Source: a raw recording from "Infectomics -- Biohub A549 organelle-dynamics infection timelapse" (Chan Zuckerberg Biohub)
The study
Live A549 human lung adenocarcinoma cells carrying fluorescent reporters are imaged in 3D over time on Mantis, a correlative label-free and light-sheet fluorescence microscope, under three conditions: uninfected, Dengue virus (MOI 5) and Zika virus (MOI 5), with 81 fields each for this marker.

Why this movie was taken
It is one of many fields of the uninfected control (no virus or vehicle added), collected for comparison with the infected wells; it was not chosen for any event. Left: fluorescence, green = CAAX-mScarlet (plasma membrane), magenta = H2B-IFP (nucleus). Right: label-free phase of the same field, one plane. 0.260 µm per pixel; 11 frames, 120 min apart, from 5 h to 25 h after the other wells were infected (taking the archive's 'hours post perturbation' as the first frame). Fluorescence is a projection that may not span the cells' whole depth, shown at gamma 0.7 and fixed contrast; the brightest parts can saturate. Bleaching, drift and focus are not corrected. Fields of one well can overlap, so they are not independent replicates.

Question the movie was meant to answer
How do the plasma membrane, nuclei and label-free appearance of uninfected cells behave over these 20 h, as a baseline for infected wells?

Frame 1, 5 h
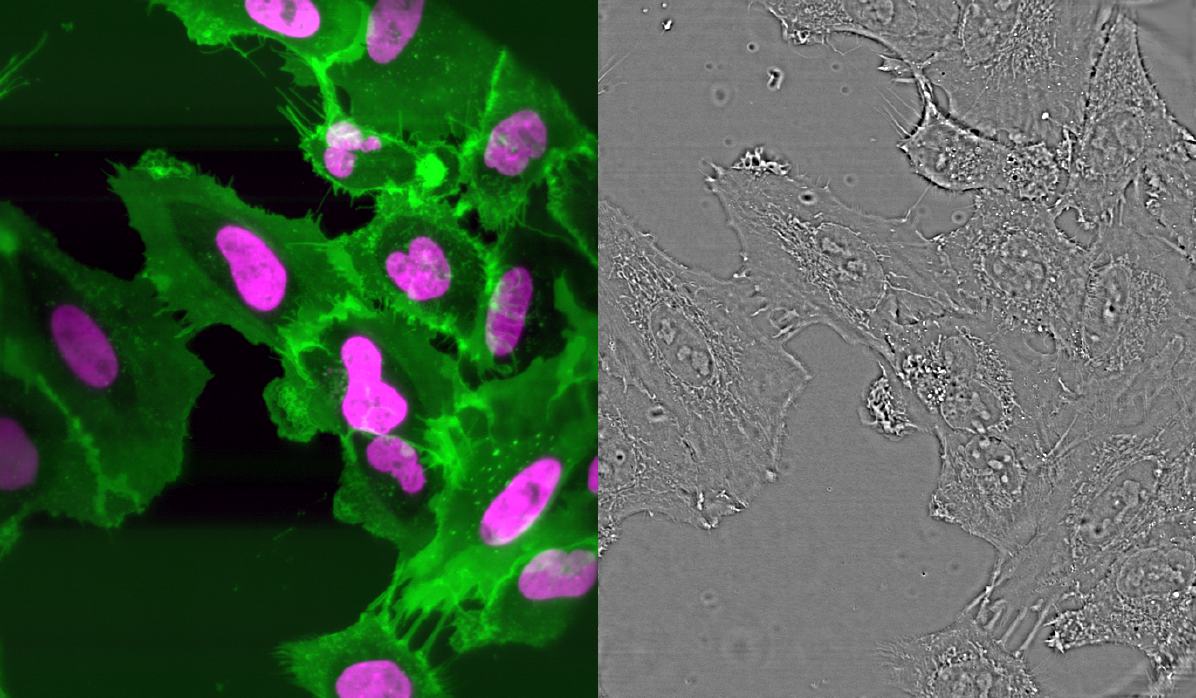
These uninfected A549 cells form a loose, subconfluent epithelial sheet, crawling and adhering to one another around open substrate. Prenylation of the CAAX tail anchors mScarlet to the inner face of the plasma membrane, so it brightens where membrane folds, ruffles or overlaps. H2B-IFP is built into nucleosomes and reports chromatin, and so nuclear shape, division or death. Phase adds nucleoli and cytoplasmic granules that neither reporter marks. Dengue and Zika remodel ER membranes and can kill cells, so this well shows how much change occurs without virus.

At 5 h the cells are mostly well spread and look viable. Cells facing the gap extend broad, thin lamellae, and two carry crumpled, CAAX-rich membrane at their margins, probably ruffles. Fine spikes fringe many edges, and strands bridge some neighbours; these could be filopodia or retraction fibres, which one frame cannot separate. No nucleus shows condensed mitotic chromosomes, and nucleoli are visible in phase, so the cells appear to be in interphase. Several nuclei are lobed, and one small cell has chromatin in two large lobes plus a small body, perhaps a micronucleus left by an earlier faulty division. Such irregularity is common in cancer lines and here needs no virus. H2B intensity differs widely between cells, probably mainly through reporter expression, with DNA content possibly contributing.

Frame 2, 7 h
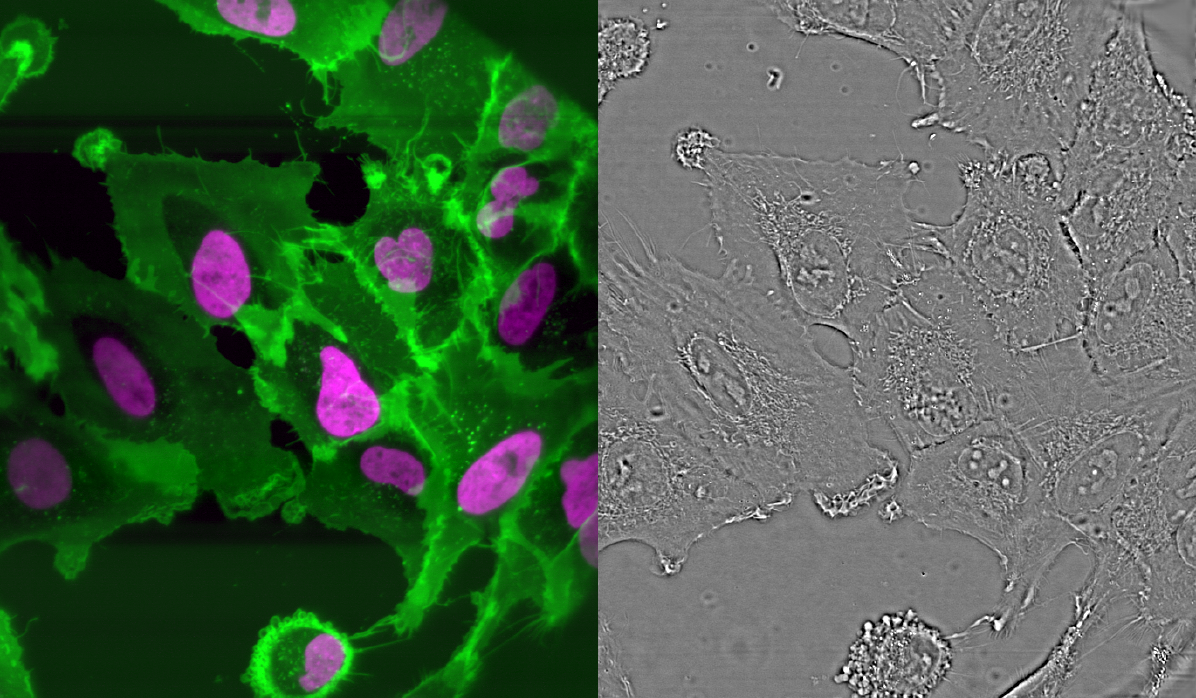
The uninfected cells are actively reshaping the sheet: those beside the central gap have pushed their lamellae across open substrate and met, leaving only small holes between the left-hand cell and its neighbours. This is probably actin-driven spreading, and crumpled, CAAX-rich ruffles still mark some free edges.

The cell at the lower edge did the opposite, pulling in its spread margin and rounding up under a coat of membrane blebs or folds. Thin strands still tie it to its neighbour, which favours retraction fibres for the earlier strands there. Its chromatin is not condensed into mitotic chromosomes, so it could be losing adhesion, preparing to divide or becoming stressed.

The small cell with fragmented chromatin has probably crawled from the gap edge in among its neighbours, since a similarly lobed nucleus now lies there. The dumbbell-shaped nucleus became pear-shaped, whereas the heart-shaped one kept its cleft. Some nuclear irregularity is therefore changeable, probably as spreading and cytoskeletal tension shift, and some is more lasting.

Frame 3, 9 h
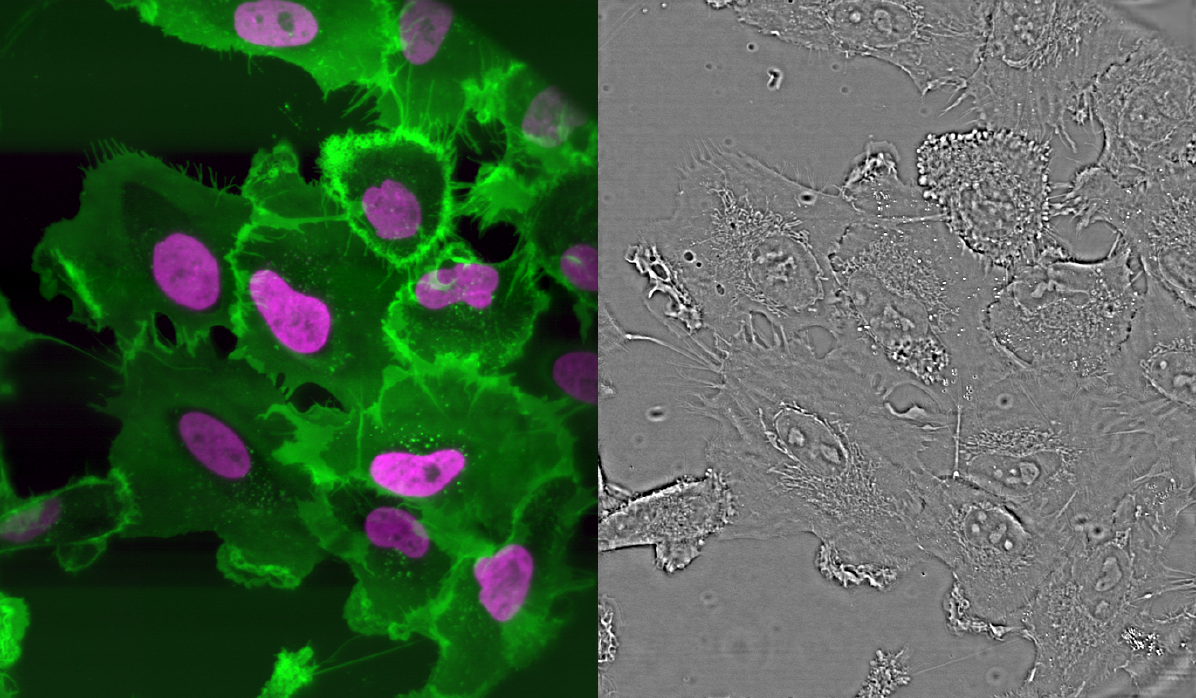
The uninfected sheet keeps exchanging neighbours as its cells crawl. In two hours the oval nucleus has probably shifted about 21 µm, the pear-shaped one about 26 µm and the left-hand one about 29 µm. The left-hand cell has drawn its rear off the substrate, leaving strands that look like retraction fibres.

The cell with the heart-shaped nucleus has contracted from a flat lamella into a compact body rimmed by CAAX-rich blebs or folds, like the lower-edge cell earlier. Its chromatin remains uncondensed, so mitosis is not evident; actomyosin contraction with loosened adhesion is likely, but early rounding or stress remains possible. The lower-edge cell has mostly left the field, so its fate is unknown.

The heart's cleft is now only a notch, so its depth can change too; the small cell's nucleus keeps its lobes even though that cell has spread. The oval nucleus has bent into a kidney shape, with CAAX puncta, probably endosomes or Golgi-derived vesicles, clustered at its concave side.

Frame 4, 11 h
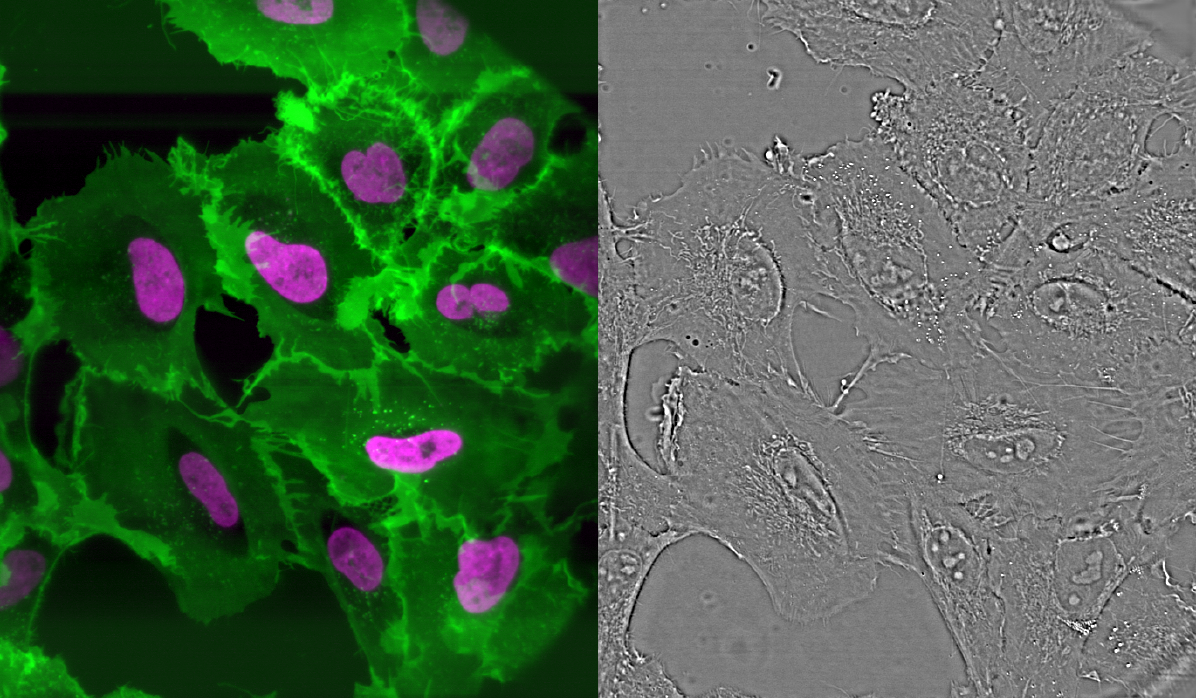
The cell with the heart-shaped nucleus has respread: it is flat again in phase, and its refractile rim is gone except for a cluster at its free corner. Its contraction was therefore reversible within two hours, probably renewed adhesion and actin-driven spreading, which argues against mitotic entry or death. The nuclear cleft has deepened again, so its near-loss at 9 h was temporary, perhaps a change of tension or viewing angle.

Elsewhere the sheet both opens and closes. The earlier left-hand cell has crawled inward and now lies below another cell, which takes the name left-hand cell from here on. The small holes between these two and their neighbours have given way to one larger gap crossed by a tethering strand, while the lower cell has pushed a broad lamella into open substrate and its nucleus has narrowed, probably from stretching. More cells have arrived from the left. Serrated, CAAX-rich sheets cross the tip of the pear-shaped nucleus and part of another nucleus, so at least some bright bands between neighbours are overlapping lamellae.

The small cell's chromatin now forms two rounded lobes with a tight waist; one constricted nucleus or two touching nuclei would fit. CAAX puncta persist beside the kidney-shaped nucleus, consistent with a stable perinuclear vesicle pool.

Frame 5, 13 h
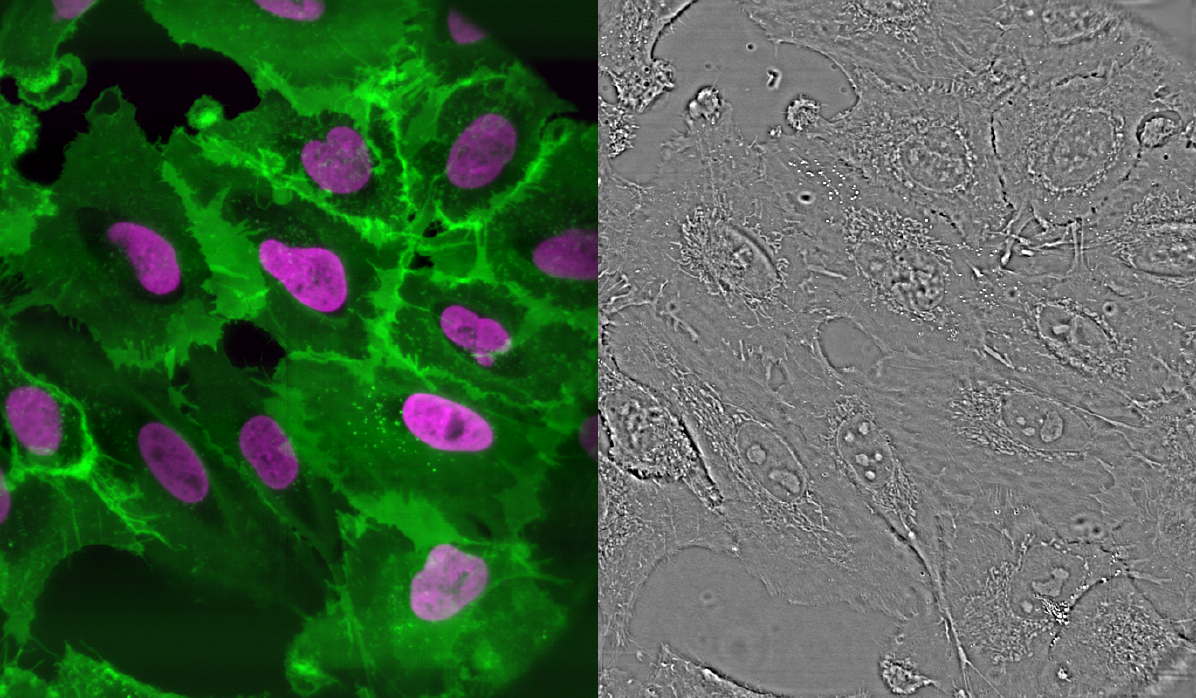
The uninfected sheet is tightening again as cells crawl into its gaps. The cell at the right of the lower gap has probably moved its nucleus about 36 µm into the sheet, drawing out a long, thin rear that phase shows still attached; forward traction is outpacing tail release. A cell has entered from the left and covered the slit there, while spreading lamellae have shrunk the central hole.

The kidney-shaped nucleus has straightened to an oval and shifted away from its CAAX puncta, which now lie at one side in granule-rich cytoplasm. Its bend was therefore temporary, and nucleus and vesicles can be repositioned separately. The small cell's two lobes now look broadly joined, favouring one constricted nucleus. The small H2B body is seen again, touching the nucleus by a short neck, so it is more likely a nuclear bud or third lobe than a detached micronucleus.

The heart-shaped nucleus keeps its cleft. Beside that cell's free corner, a rounded, CAAX-rich structure without H2B is probably a circular ruffle or retracting protrusion, though shed cytoplasm is possible. No mitotic chromosomes are visible.

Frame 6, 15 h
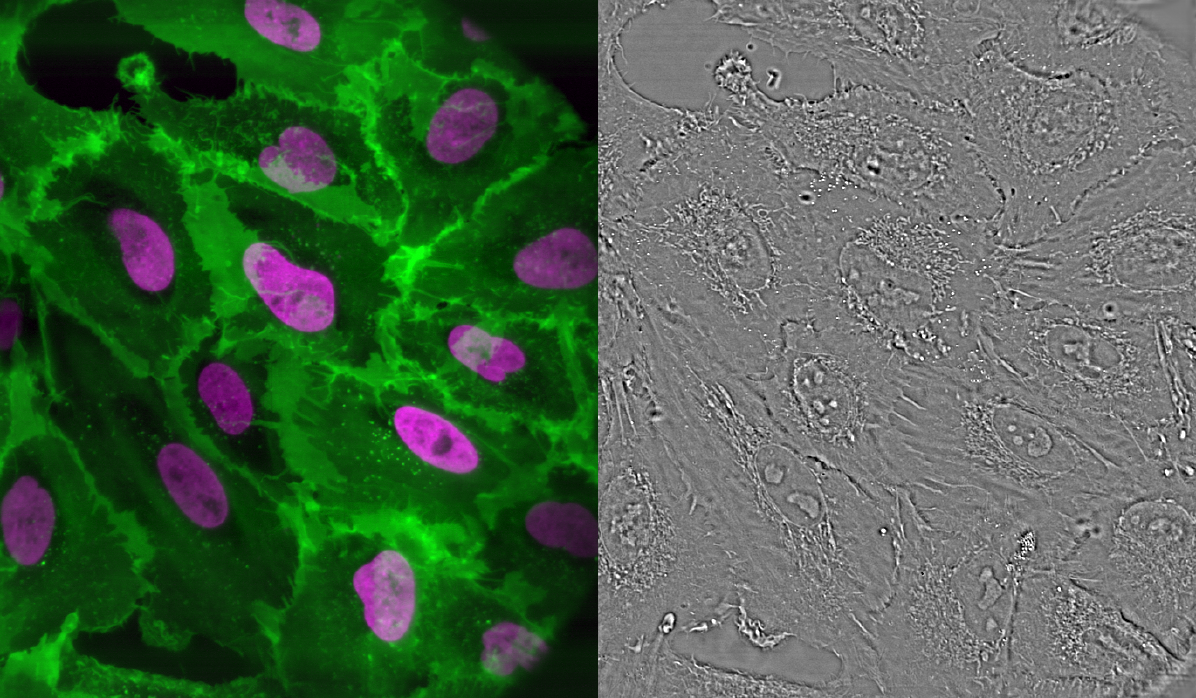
The uninfected cells have nearly closed their sheet, more by crawling and spreading than by proliferation, as no nucleus shows mitotic chromosomes. The cell with the long rear has moved its nucleus about 18 µm further toward the former central hole, which is now covered. Its tail is gone in phase and its body is compact, so the lagging adhesions have probably released. At lower left, a flat cell has advanced into the lower gap; its H2B brightness better matches the neighbour whose nucleus was at the field's edge at 13 h than the compact, refractile cell, whose fate is therefore uncertain.

Neighbours widely override one another: sharp-edged CAAX sheets cross the heart-shaped, pear-shaped and small cells' nuclei and continue beyond them. This strengthens the overlap reading of the bands; the pale nuclear patches are superimposed membrane, not chromatin change. Contact evidently does not stop these lamellae.

The heart keeps its cleft, and the small cell's third H2B body is still there, now pressed against the nucleus as a lobe. A rounded CAAX body without H2B remains at the upper gap; whether it is the earlier one is uncertain.

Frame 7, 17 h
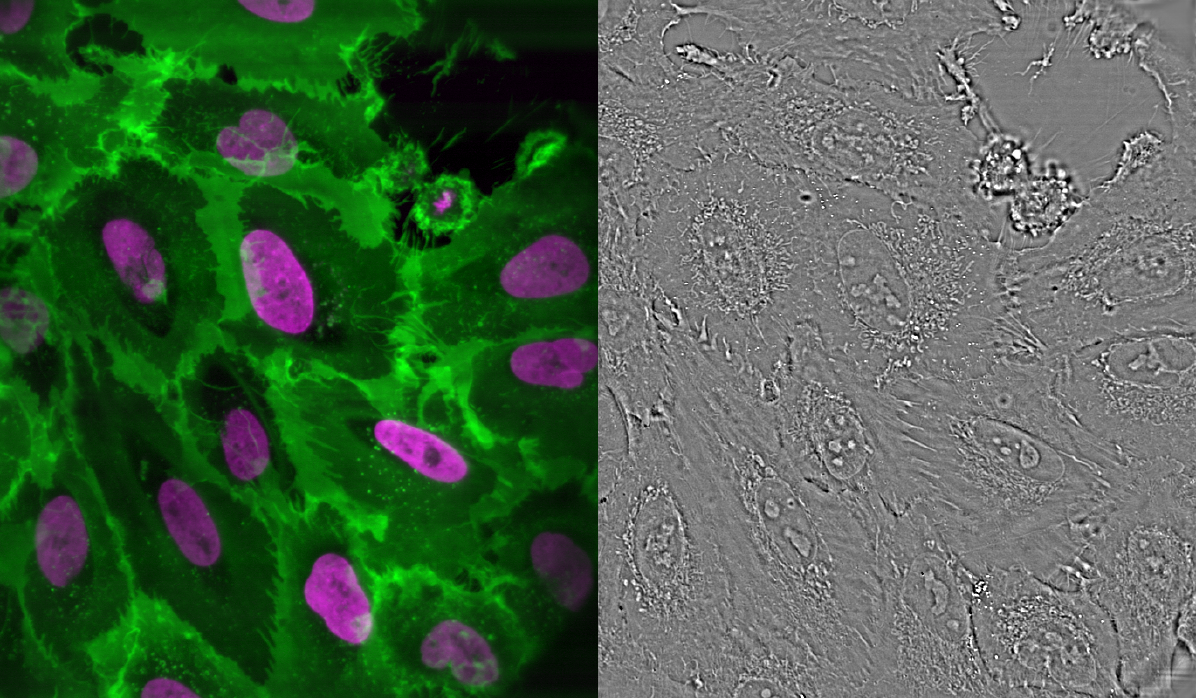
The uninfected sheet has torn open at its upper right: the flat interphase cell there has disappeared, leaving bare substrate strewn with membrane strands, probably retraction fibres. Beside the gap sit two touching, granular, rounded bodies. One holds compact, irregular H2B under a convoluted CAAX coat, and the other has only faint H2B. Unlike the earlier reversible contraction, this involves condensed chromatin. Mitotic rounding and late division within two hours would fit two touching daughters, but the small, unequal H2B masses and ragged membrane equally fit apoptosis. The missing cell is the likely source, though no frame captured the transition.

Elsewhere spreading and crawling continue. The lower-left gap has closed and the upper-left one has nearly closed, while the small cell has probably moved about 15 µm away from the sheet's centre. The pear-shaped nucleus is now a smooth oval with puncta still alongside, whereas the heart keeps its cleft. Membrane sheets still cross both nuclei, so overriding can persist for hours.

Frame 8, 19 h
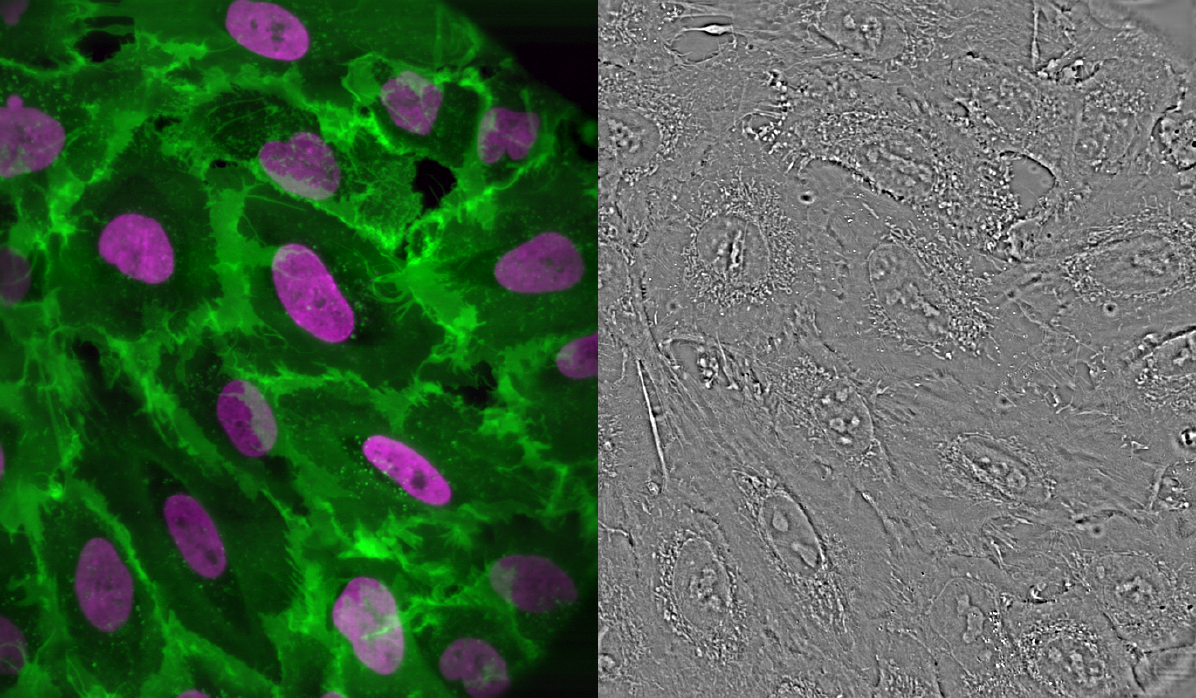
The uninfected sheet has probably just completed a cell division. Where the two rounded bodies sat beside bare substrate, two flat cells now lie side by side with smallish nuclei of similar H2B intensity, one notched. This fits daughters whose chromatin decondensed and whose nuclear envelopes re-formed as they re-adhered and spread, closing all but a small hole. My 17 h note therefore gave apoptosis too much weight; the second body's faint H2B may reflect chromosomes outside the projected depth. Because no frame caught the transition, death of the bodies followed by immigration remains possible, and a convoluted CAAX structure without H2B persists beside the hole.

The cell with the heart-shaped nucleus has moved about 10 µm toward the former gap. Its CAAX surface is densely wrinkled and its phase boundary sharper, so it has probably partly contracted, gathering surplus membrane into folds. The left-hand nucleus has become rounder and free of overlying membrane, while a small opening has appeared between cells on the right: remodelling continues alongside proliferation.

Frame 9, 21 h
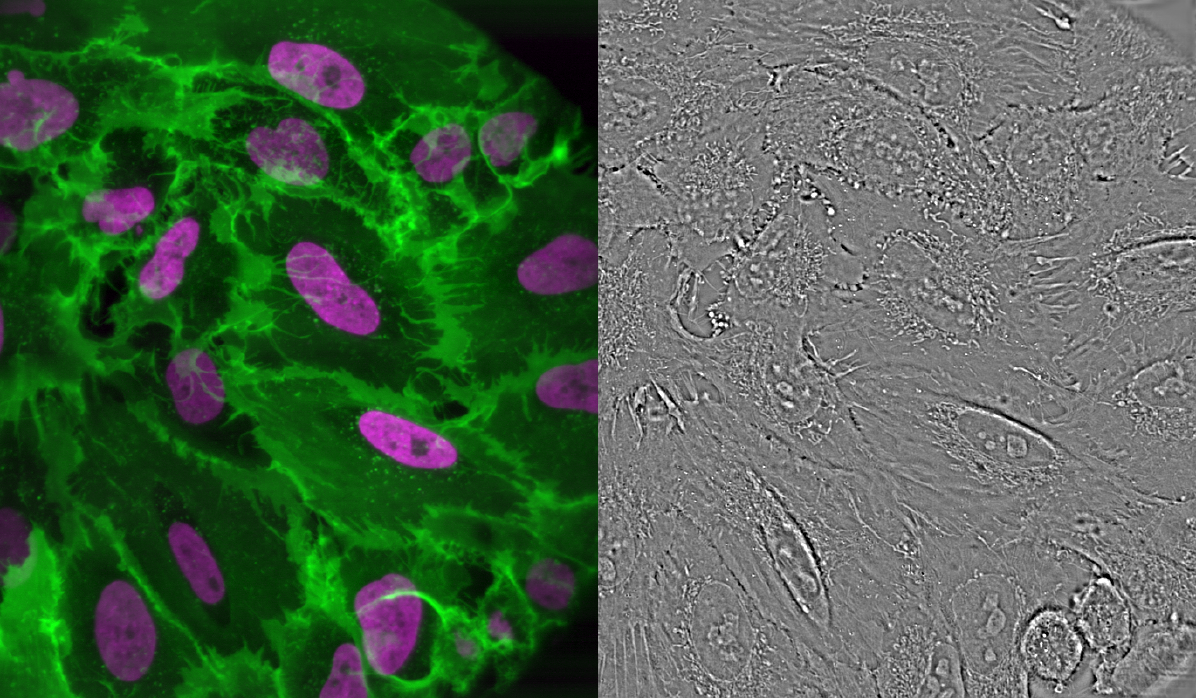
The left-hand cell has probably divided: its single rounded nucleus has given way to two smaller, similarly H2B-bright nuclei about 18 µm apart, one elongated and one lobed, together carrying at least as much H2B as the mother. A tiny separate H2B body, under 3 µm², lies between them; a chromosome or fragment left behind in anaphase would fit. The pair lie beside newly bared substrate, as expected if the mother rounded up, pulled back from its neighbours and is now respreading as two daughters. Its nuclear rounding at 19 h may have been an early sign, though mitosis itself fell between frames. CAAX-rich strands now splay over the nuclei below and to the right, probably retraction fibres or folds left by withdrawing membrane.

At lower right, two touching, granular, refractile bodies stand where a flat cell lay, with small, weak H2B masses. They resemble the 17 h pair, so late division is likely, with chromatin partly outside the projected depth; apoptosis remains possible until they respread or fragment.

The earlier presumed daughters remain flat, with rounded nuclei, and their hole has closed, supporting division over death there. The small opening on the right has mostly closed too, leaving a dim patch nearby.

